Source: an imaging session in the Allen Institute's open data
# After a small eye movement, a repeated picture stirs visual cortex as much as a new one

A mouse sits with nothing to do while the same photograph flashes again and again. About three times a minute its eye makes a small sideways jump, a saccade. If the photograph returns within the next half second, excitatory cells in the upper layers of primary visual cortex answer it more than twice as strongly as usual. That is at least as much as they give to a different photograph, the event this mouse was trained to detect.

The eye also has a lasting effect. Where it comes to rest changes which picture many cells prefer, and explains part of why running helps some cells more than others. Running has an aftermath of its own: for several seconds after a bout, responses to a repeated picture fall below half their resting size, although the pupil is still wide. Together, eye position and recent movement predict about a third of the flash-to-flash variation in the population's response to a repeated picture, though only about a tenth of that in single cells.

## The circuit and the experiment

Excitatory cells in layer 2/3 of primary visual cortex (V1) receive visual input largely through layer 4 and pass their output to deeper layers and higher visual areas. Each looks at a limited patch of the retinal image, its receptive field. Local inhibition keeps their firing sparse, while inputs related to movement and arousal adjust how readily they fire.

This Allen Institute session followed 530 such cells for 75 minutes, in one plane 175 µm deep in a 105-day-old, head-fixed female mouse. The cells expressed the slow calcium indicator GCaMP6s. For an hour, one of eight natural pictures appeared for 250 ms, with 500 ms of grey between flashes. The picture changed 359 times, and 174 flashes were omitted. Five minutes of grey screen came before and after, and ten repeats of a 30-second film ended the session.

The mouse had learned to lick for water when the picture changed, using other pictures. This was its third session with the present set, and its first with that set in which the spout was withdrawn. It ran for only 9% of the hour, so long still periods separate the effects of eye movements from those of locomotion.

"Activity" below means the summed size of calcium transients, after removing the glow of surrounding axons and dendrites. These transients probably favour bursts over single spikes. Responses are compared with an "ordinary repeat": the fourth or later showing of the same picture, nearby in time, with the mouse still and no recent saccade. Ranges in brackets are 95% confidence intervals.

## 1. A dozen cells at a time identify the picture

Fluorescence began rising about 80 ms after a picture appeared. At least one picture drove 407 cells (77%), yet an average flash produced transients in only 12. The typical driven cell answered just 6% of the flashes of its best picture. Only 14 cells answered more than half, and 55 cells supplied half of all activity during flashes. Even so, the population identified the picture on 97% of held-out flashes, against a chance level of 12.5%.

A change of picture evoked 1.75 times the ordinary response (1.62–1.88), with no reward on offer. By the second showing this had fallen to 1.15. The probable cause is adaptation: inputs used by the old picture weaken, while those used by the new one are rested. Modelling of this task supports short-term synaptic depression as a candidate mechanism (Hu et al., 2021, PLoS Computational Biology).

## 2. The flash after a saccade is amplified

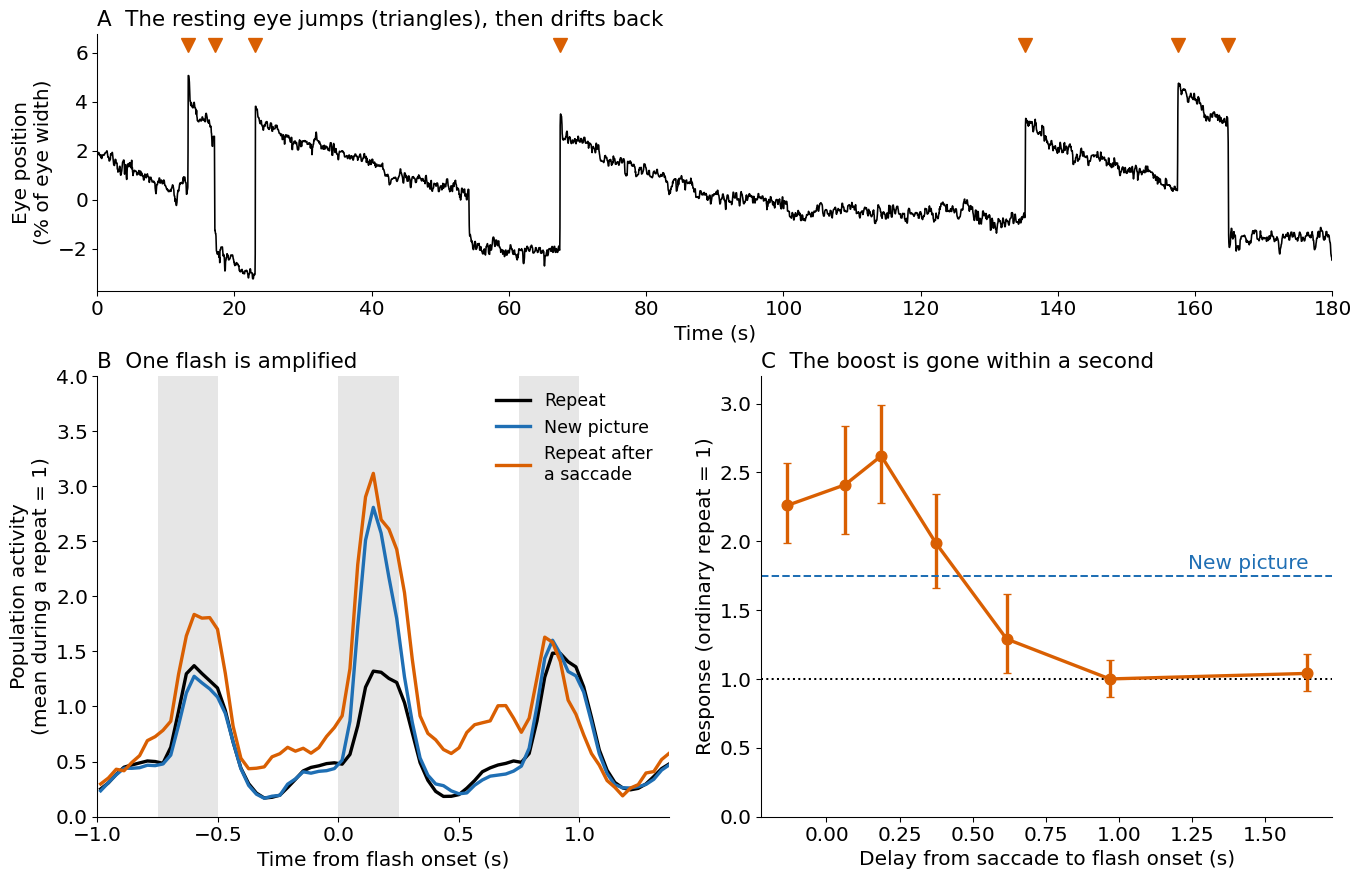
The resting eye traced a sawtooth, jumping sideways and then sliding back over tens of seconds (panel A; triangles mark detected saccades). Of 172 saccades made at rest during the pictures, 85% went in the same direction. A typical jump covered about 4% of the eye's visible width, probably a few degrees.

On 98 occasions a saccade fell in the grey gap before a repeated picture, so no picture swept across the retina. The following flash evoked 2.3 times the ordinary response (2.1–2.5; panel B, with flashes shaded). Randomly shifted saccade times never gave more than 1.5. About 20 cells answered, compared with 10 for an ordinary repeat and 16 for a new picture. The effect appeared with all eight pictures and throughout the hour. Its lead over a new picture depends on the measure: in mean fluorescence the two were about equal, at 2.8 and 2.6 times.

The boost was brief (panel C). It reached 2.6 for flashes arriving 120–250 ms after the saccade and was gone by one second. It also kept the picture's identity. Cells preferring the picture on screen made up 12% of the population but supplied 40% of the extra activity, compared with about 60% of an ordinary response.

One explanation is purely visual. The saccade moves the picture onto unadapted inputs, so that to the cortex it is a new picture. This probably contributes, but three observations suggest more. Saccades on a steady grey screen, where only the screen's edges and surroundings shift, also raised activity, 1.8-fold over 32 saccades, although the added activity was only about 30% of that seen among pictures. The flash before the saccade was already enhanced, by 1.3 times (1.1–1.6), when the eye had not yet jumped. And larger saccades gave no larger boost, though their sizes spanned a narrow range.

The eye did not move alone. The pupil and eyelids widened, and the brain shifted slightly, starting about a tenth of a second before the jump and in opposite directions for opposite saccades. In head-fixed mice, saccades accompany attempted head turns (Meyer et al., 2020, Current Biology), so each probably marks a larger orienting movement. Arousal probably plays a part, since pupil dilations with no detected saccade came with 1.5-fold responses. But saccades with little dilation still gave 2.1, and those with the least brain movement gave 2.2.

Other work shows that mouse V1 receives a non-visual saccade signal from the pulvinar, a thalamic nucleus, and responds to saccades even with both retinas silenced (Miura and Scanziani, 2022, Nature). My best guess is that a signal of this kind, or one tied to the attempted head turn, combines with a brief rise in arousal to lift cells toward threshold just as partly fresh visual input arrives. Whatever the cause, a downstream cell that merely summed this population could easily mistake an eye movement for a change in the world.

## 3. Eye position shapes which cells answer

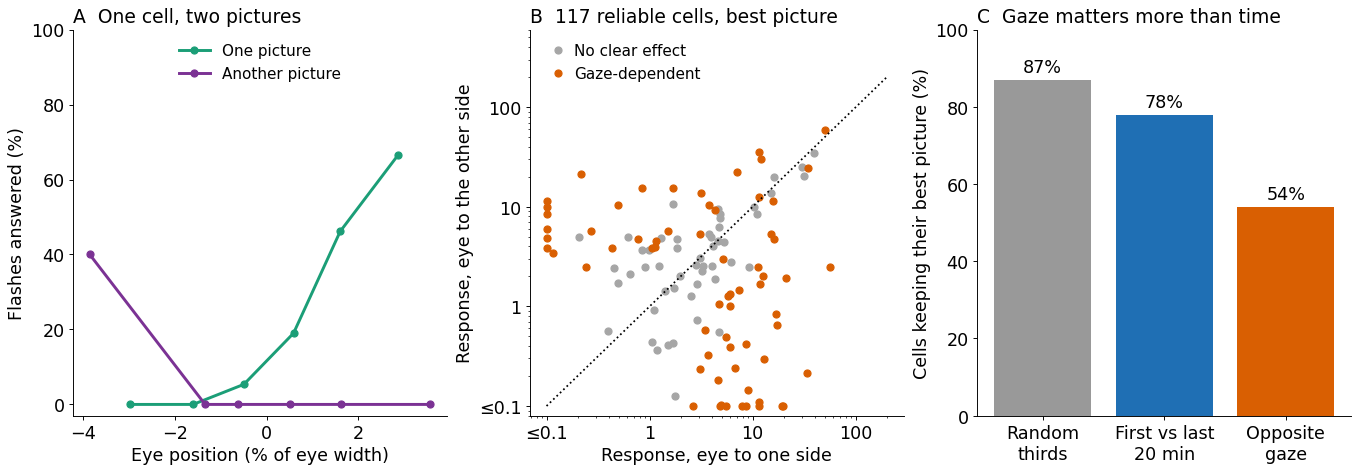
Long after a saccade's boost had faded, the position of the eye still mattered. The striking example in panel A answered one picture on 67% of flashes with the eye to one side, and never with the eye to the other. For a second picture its pattern was reversed.

Such effects are measurable in the 117 "reliable" cells, those that answered at least a tenth of the ordinary repeats of their best picture. In 66 of them (56%), the response depended on horizontal eye position, after allowing for pupil size, time and recent running. The two outer thirds of eye positions lay only about one saccade apart. Between them, the median reliable cell's response differed 3.9-fold, against 1.4-fold by chance (panel B, logarithmic axes).

One side favoured 28 cells and the other favoured 38, so gaze mostly exchanged one set of active cells for another. Only 54% of reliable cells kept the same best picture on both sides, compared with 87% between random thirds of the session (panel C). A readout of picture identity learned at one eye position was 92% correct there and 69% correct at the other.

The likely mechanism is simple: a small shift carries an edge or texture into or out of a receptive field. If eye position instead scaled a cell's overall excitability, it should push all that cell's responses the same way. Yet among 51 cells with gaze effects for exactly two pictures, 20 had effects of opposite sign. A cell's "preferred picture" is therefore probably a preference for a fragment of that picture at a particular place on the retina.

## 4. Preferences mostly last the hour, while responses shrink

Time disturbed preferences less than gaze did. Between the first and last 20 minutes, 78% of reliable cells kept their best picture. Between the middle and last 20 minutes, 88% did, as many as between random samples. Most of the reorganisation thus came early. Across all 407 driven cells, many with few transients, first-to-last agreement was 51%, against 60% between random samples.

Response strength changed more. Summed responses to the cells' best pictures fell by about a quarter from the first 20 minutes to the last, with most of the decline over by 25 minutes. Among reliable cells, 30 weakened significantly and 8 strengthened. A readout learned early was 80% correct late in the hour, compared with 93% for one learned late. Yet the late readout worked just as well on early flashes, as expected if some cells faded while a stable core remained.

Resting fluorescence fell by only 4%, which argues against bleaching. The resting pupil grew by 18%, which argues against simple drowsiness. Slow habituation to pictures that are still fairly new, and now unrewarded, is plausible. A slight drift of focus cannot be excluded, and one session cannot show whether the loss outlasts the day.

## 5. Running raises responses, and gaze shapes who benefits

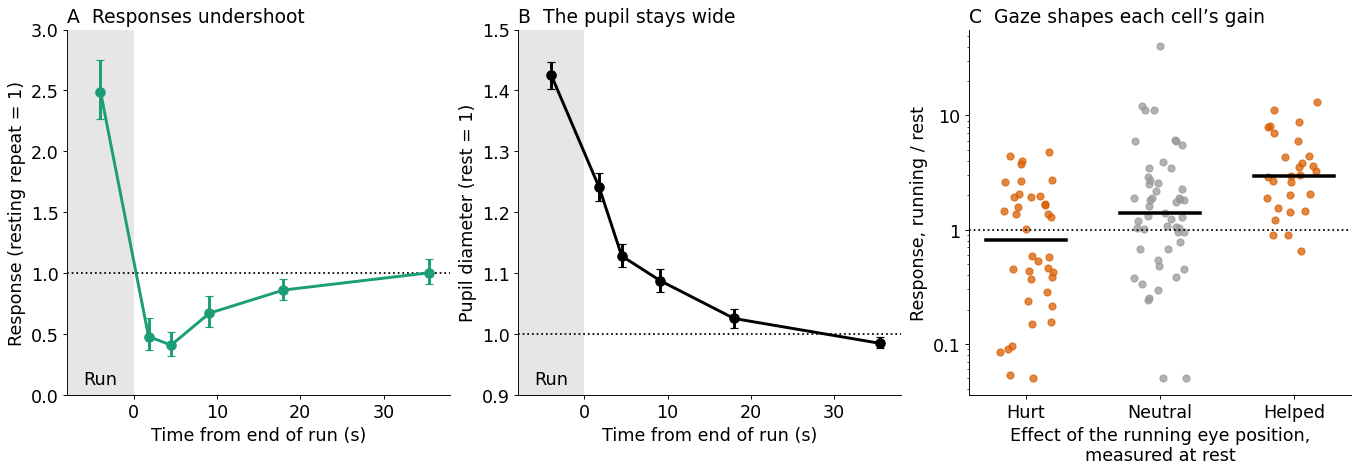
The mouse ran in 35 short bouts during the pictures, typically lasting 8.5 seconds. Repeated flashes then evoked 2.5 times the ordinary response (2.3–2.8; panel A), or 1.9 times in mean fluorescence. Saccades were nine times more frequent during running, but flashes with no saccade in the preceding second still gave 2.2 times the ordinary activity.

Individual cells differed widely. Running significantly enhanced 140 of the 530 (26%) and suppressed 13 (2%). Among reliable cells, these differences repeated between alternate bouts, with a correlation of 0.77.

Part of that individuality came from the eye. During running it sat, on average, about half a saccade to one side. Cells that were helped by this position at rest had a median running gain of 3.0. Cells that were hurt by it had a gain of 0.8, and the remainder 1.4 (panel C). Against resting flashes at matched horizontal eye positions, the three groups converged on gains of 2.0, 1.8 and 1.8. Running therefore seems to combine an amplification with a shift of the retinal image that rewards some cells and penalises others.

Most of the individuality survived this matching, however. Differences between cells still repeated across bouts, with a correlation of 0.69, and 12 of the 13 clearly suppressed cells stayed suppressed. What remains could belong to the cells themselves, or to vertical gaze, since the centre of the widening pupil also moved vertically, beyond its usual resting range.

Running raised activity 2.6-fold during the film but only 1.1-fold on the grey screen. The grey estimate rests on 40 seconds of running and is uneven, with a doubling in two early bouts and no rise in five late ones, so it does not show that the boost needs a picture. In other work, running excited such cells almost as much on grey as with gratings, and lost most of its effect only in darkness (Pakan et al., 2016, eLife). Disinhibition through VIP interneurons, which inhibit other inhibitory cells, is one proposed mechanism, although that study found it insufficient as a general account.

## 6. After a run, the circuit undershoots

When the mouse stopped, responses to repeated pictures dropped straight through their resting level. Between 0.5 and 6 seconds after a bout, they were 0.44 of ordinary (0.37–0.54), and they were below normal after 29 of 33 bouts. They recovered to 0.67 at 6–12 seconds, 0.86 at 12–24 seconds and fully thereafter (panel A above). During the trough only four or five cells answered a flash, and picture identification fell from 96% to 81%.

The pupil was meanwhile still 18% wider than at rest (panel B above). A wide pupil thus accompanied both very strong and very weak responses, only seconds apart, and cannot alone indicate how responsive this circuit is. The trough remained at matched horizontal eye positions (0.50) and in mean fluorescence (0.48). Baseline brightness fell by only 3%, making an optical cause unlikely.

Strong responses during the run may leave visual inputs more deeply adapted. In line with this, over the first ten seconds, pictures seen during the run fell to 0.45 and other pictures to only 0.75. However, the other pictures tended to come later, and the difference was not secure once delay was allowed for. Cells that running had not excited were also depressed, to 0.33, so fatigue of each cell's own firing is not enough. I suspect a mixture of adapted inputs and a circuit-wide rebound of inhibition as the running signal ends.

## 7. Pictures hold down a few cells that are busy on grey

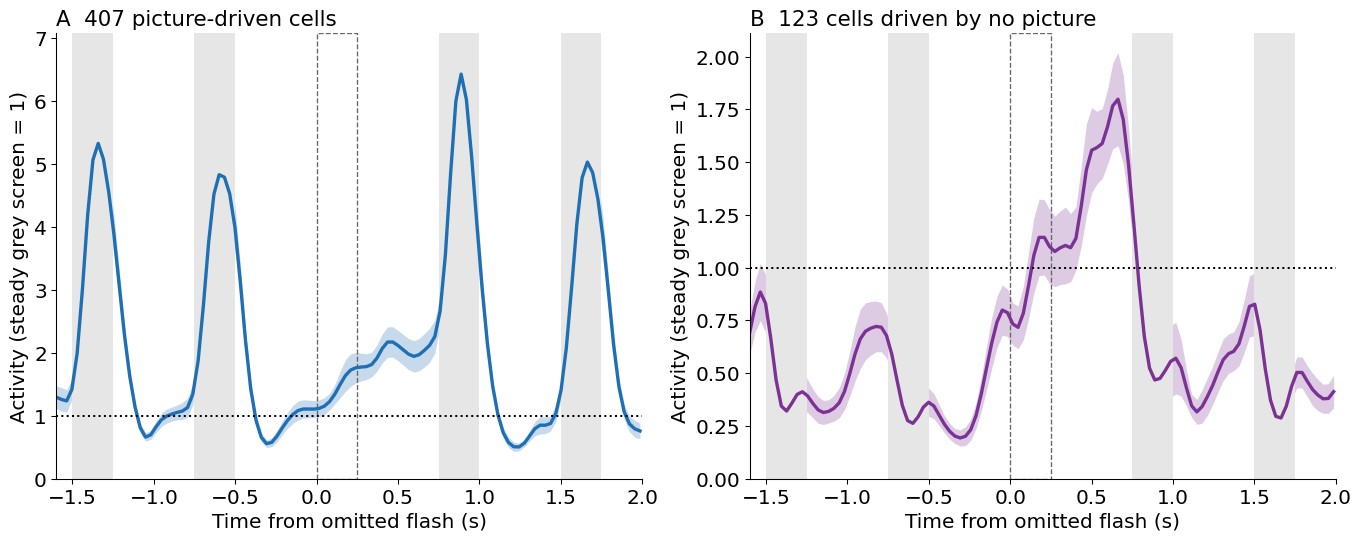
None of the eight pictures drove 123 of the cells. Of these, 55 responded repeatably to the film, so the picture set had probably just missed their features. That leaves 68 cells, 13% of the population, that were detectably driven by nothing shown. They were similar to the others in size and nearly as bright, and most produced at least 20 transients over the session.

The summed activity of the 123 cells was affected by pictures in the opposite direction. They made up 23% of the population but produced about 40% of its activity on the steady grey screen. During the picture hour their activity halved, while that of the driven cells doubled. During the flashes themselves it fell to 30% of its grey-screen level (panel B; the dotted line is steady grey). It returned when the pictures ended, so slow drift is not the cause.

A small minority carried this effect. Just ten cells supplied two-thirds of the group's activity on grey and about four-fifths of its fall. Although 40 cells were at least halved, the median cell kept about 90% of its grey-screen activity. Most were so quiet on grey that suppression would be hard to see.

The probable mechanism is shared inhibition. The few cells that match a picture recruit interneurons, which suppress neighbours that receive no matching excitation. Pictures then change which cells are active more than they change the total, which over the hour rose only 1.4-fold above grey.

## 8. A missing flash lets activity rebound

Activity dipped after every flash and began to recover before the next. When a flash was omitted (dashed outline above), the climb continued. From about 0.4 to 0.75 seconds after the missing onset, activity was 2.5 times that in an ordinary gap. Driven and undriven cells rose by similar factors. Roughly 100 cells took part detectably, though only about eight fired in any one omission, and about 20 supplied half of the increase. The next real flash evoked 1.24 times the ordinary response, as expected after a longer rest.

This could be read as a signal of violated expectation, but release from suppression is the simpler account. The climb began before anything was missing, and there was no sharp peak when the picture was due. The fifth of cells most active on steady grey supplied 74% of the increase, close to their share of activity on grey.

One result goes against a mere return to baseline: activity overshot the steady grey level by 1.9 times (1.6–2.2). A rebound from inhibition could do that, and so could an added input. In this task, VIP interneurons ramp up during omissions of familiar pictures but hardly at all with novel ones (Garrett et al., 2020, eLife). Whether they contribute by a third session with new pictures is not something these excitatory cells can reveal.

## How far this reaches

These measurements come from one plane in one mouse, and the movements were spontaneous, so their links with activity are correlations. No interneurons, thalamic inputs or head forces were recorded, and no receptive fields were mapped. The sizes of the effects, and the counts of responding cells, also depend on how calcium signals are counted. Within those limits, the session shows a sparse, accurate picture code in which eye position strongly shapes which cells speak, and their combined response varies about fivefold with the last few seconds of movement.

